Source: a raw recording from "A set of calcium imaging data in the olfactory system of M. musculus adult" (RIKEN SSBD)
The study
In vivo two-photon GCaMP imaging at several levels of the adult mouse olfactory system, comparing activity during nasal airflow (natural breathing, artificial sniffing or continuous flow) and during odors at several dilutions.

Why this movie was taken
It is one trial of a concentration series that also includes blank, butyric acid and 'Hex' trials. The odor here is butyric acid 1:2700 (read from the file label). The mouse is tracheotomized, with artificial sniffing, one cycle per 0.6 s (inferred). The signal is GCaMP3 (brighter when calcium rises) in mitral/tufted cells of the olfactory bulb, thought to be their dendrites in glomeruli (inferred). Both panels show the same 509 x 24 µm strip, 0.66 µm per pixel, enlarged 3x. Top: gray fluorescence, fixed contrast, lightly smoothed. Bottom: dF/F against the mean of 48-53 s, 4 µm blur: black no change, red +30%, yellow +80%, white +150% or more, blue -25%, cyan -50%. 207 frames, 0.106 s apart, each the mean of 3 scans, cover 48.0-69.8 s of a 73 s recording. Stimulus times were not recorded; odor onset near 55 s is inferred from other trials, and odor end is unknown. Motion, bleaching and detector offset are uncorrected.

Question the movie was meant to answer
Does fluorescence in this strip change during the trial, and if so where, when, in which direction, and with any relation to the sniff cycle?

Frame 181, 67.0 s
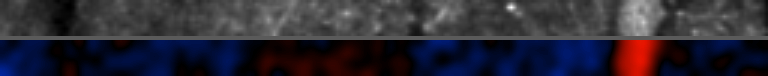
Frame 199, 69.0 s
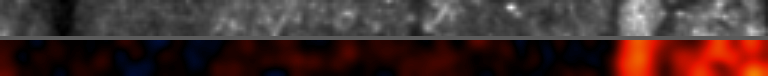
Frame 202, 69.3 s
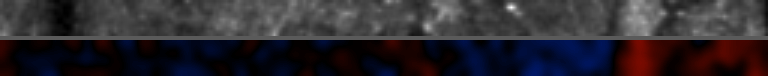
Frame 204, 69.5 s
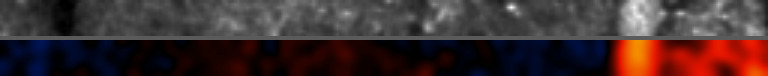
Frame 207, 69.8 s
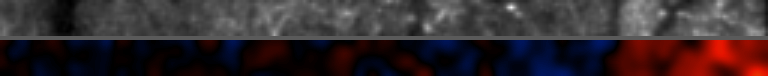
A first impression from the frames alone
Sniff-paced pulses return, then grow beyond their pre-odor size and are still large at the end. Seen: pulses restart in the patch at about 64-65 s and in its neighbour at about 66 s. They grow to about +46% and +42% by 69.5-69.6 s, against pre-odor crests of at most +15% in the patch, while the large unit and the tissue across the mid-strip gap stay within about 10% of baseline. Other trials, per the notes: present after 1:8100, absent with air alone, and no larger in the patch at 1:300. Inference: the circuit may overshoot, through rebound of sensory transduction or lifted inhibition, so that ordinary airflow becomes a stronger stimulus. Low residual odor reaching glomeruli that are recovering sensitivity is the main rival. It predicts the same growth as adaptation lifts.

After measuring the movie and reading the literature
Sniff pulses return larger and earlier after odor
In one mouse, seconds after butyric acid nearly silenced a spot in the olfactory bulb, its sniff-by-sniff pulses came back larger and 60-105 thousandths of a second earlier in the sniff in all three butyric acid trials examined, for a reason (leftover odor or a true after-effect) that these recordings cannot settle.

What cannot be tested comes first: no odor, valve or sniff trace exists, so whether odor remained in the nose is unknown. One mouse, one strip, one trial per dose.

What is seen: butyric acid at about 55 s strongly excites two units at the right of the strip, which then fall below baseline and nearly lose their sniff pulses. The pulses return at about 64-66 s and grow past pre-odor size: in the patch in 3 of 3 butyric trials (1:2700, 16 to 36%; 1:8100, 13 to 37%; 1:300, 17 to 30%), in the neighbor in 2 of 3, and in neither unit in the one blank or one Hex trial. They are still large when the clip ends.

The patch pulses also return earlier in the sniff, by 105, 63 and 59 ms at 1:8100, 1:2700 and 1:300, with intervals that exclude zero; blank and Hex intervals include it. The shift is present in 3 of 3 while the pulses are still small. The neighbor moves earlier in 0 of 3. A simulation of averaging and detrending gives a false late shift of at most 23.5 ms, and reference tissue moves by at most 23 ms. Blur mixing and color decoding are unlikely, because all patch columns and both channels agree.

The first reader proposed that plain airflow becomes a stronger stimulus. In the patch this does not explain the early timing by itself. In the neighbor it fits. Leftover odor on recovering units is my leading reading, at 45%. The same two units pulse in the 'blank', pre-odor patch timing across trials looks like carry-over, and post-odor transients from incomplete clearance are described in PMC6597857.

Several measurements go against it. During odor the patch is later, not earlier, in 3 of 3, and the neighbor is earlier in 3 of 3 but not afterward; late timing resembles odor-period timing in 0 of 6 unit-trials, although desensitization makes this an unmatched test. Patch return is not delayed by stronger odor, and the weakest dose has the largest shift. Enlarged patch pulses in the blank keep their timing. True rebound (30%) and a lasting circuit timing change (20%) therefore stay open; artefact is about 5%.

Against PMC6597857, what is left as new is the near-silent gap, the growth beyond pre-odor size, and early timing in one unit only. The likely source paper, Iwata et al. 2017, could not be opened and may report it. A photoionization detector at the nose, clean-air flushing and longer recordings would decide.

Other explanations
1. True rebound of transduction or lifted inhibition, so that clean airflow drives more activity: about 30%. FOR: patch return not delayed by stronger odor; neighbor grows at airflow timing in 2 of 2 overshooting trials. AGAINST: patch timing shift precedes growth in 3 of 3, though raised excitability could itself advance timing; pre-odor lag pattern.
2. Lasting change in timing within one unit's circuit, for example tufted against mitral weight or altered inhibition: about 20%. FOR: only the patch shifts, across its whole width; its late timing is unlike its odor-period timing. AGAINST: no direct evidence; cells are not resolved.
3. Artefact of motion, focus, bleaching, averaging, scaling or sniff-clock change: about 5%. A simulation of same-phase pulses growing on a ramp, with 3-scan averaging and noise, gives a false late shift of 3.6+-5.8 ms, worst 23.5 ms in 200 runs, against -59 to -105 seen; for the short gap window the false spread is larger, 1.4+-25.7 ms, against -81 to -119. Sniff period is 0.598-0.599 s in all five trials. Late shift in left and mid-strip tissue is at most 23 ms.
4. Odor still being delivered: unlikely; several units in other trials fall at about 61-62 s, but odor end is unrecorded and the large unit falls at 62-64 s in butyric trials.

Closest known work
Nearest opened: PMC6597857 (keyword passages). Artificial inhalation with mitral/tufted imaging; small transients just after odor are said to reflect odorant not cleared from the nose. Same: inhalation-linked activity after odor end. Left as new here: a near-silent gap, growth beyond pre-odor size, and earlier timing in one unit but not its neighbor.
PMC4585128 (opened, passages): 30 s odor reduces glomerular responses for minutes, attributed to the periphery. Differs: depression, no overshoot.
PMC8474650 (opened, passages): mitral/tufted adaptation exceeds that of input; leaves recovery time open. Differs: no airflow pulses.
PMC4672005 (opened, passages): mitral/tufted latency and amplitude against concentration and adaptation. Differs: during odor.
PMC13116878 (opened, passages): airflow-driven basal glomerular activity. Differs: no post-odor pulses in passages read.
PMC3578271 (abstract opening only; not opened): offset-coding juxtaglomerular neurons. Differs: cell type.
Iwata et al. 2017 could not be opened and could contain the result.

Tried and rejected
Early timing as 'odor-like' timing: I used this in my first draft and withdraw it. Odor-period shifts go both ways: patch later in 3 of 3, neighbor earlier in 3 of 3, midL earlier at 1:300 and in Hex.
80-130 ms as the size of the shift: replaced by 59-105 ms on each trial's own clock.
Early timing as a by-product of larger pulses: not favored; present with small pulses in 3 of 3, absent with larger blank-window pulses.
Artefact of averaging, ramp or detrending: simulated, too small. Mixing with patch edges: uniform over six columns. Color decoding: gray agrees. Motion, splice or sniff-period change: not supported.
Per-cycle timing is noisy: single pre-odor outliers reach -125 ms (1:8100) and -208 ms (Hex), so only averages are used.
First reader's 'absent with air alone': true at 64-70 s only; blank pulses at 55-61 s. 'No larger in the patch at 1:300': it does overshoot its own baseline, less than at weaker doses.

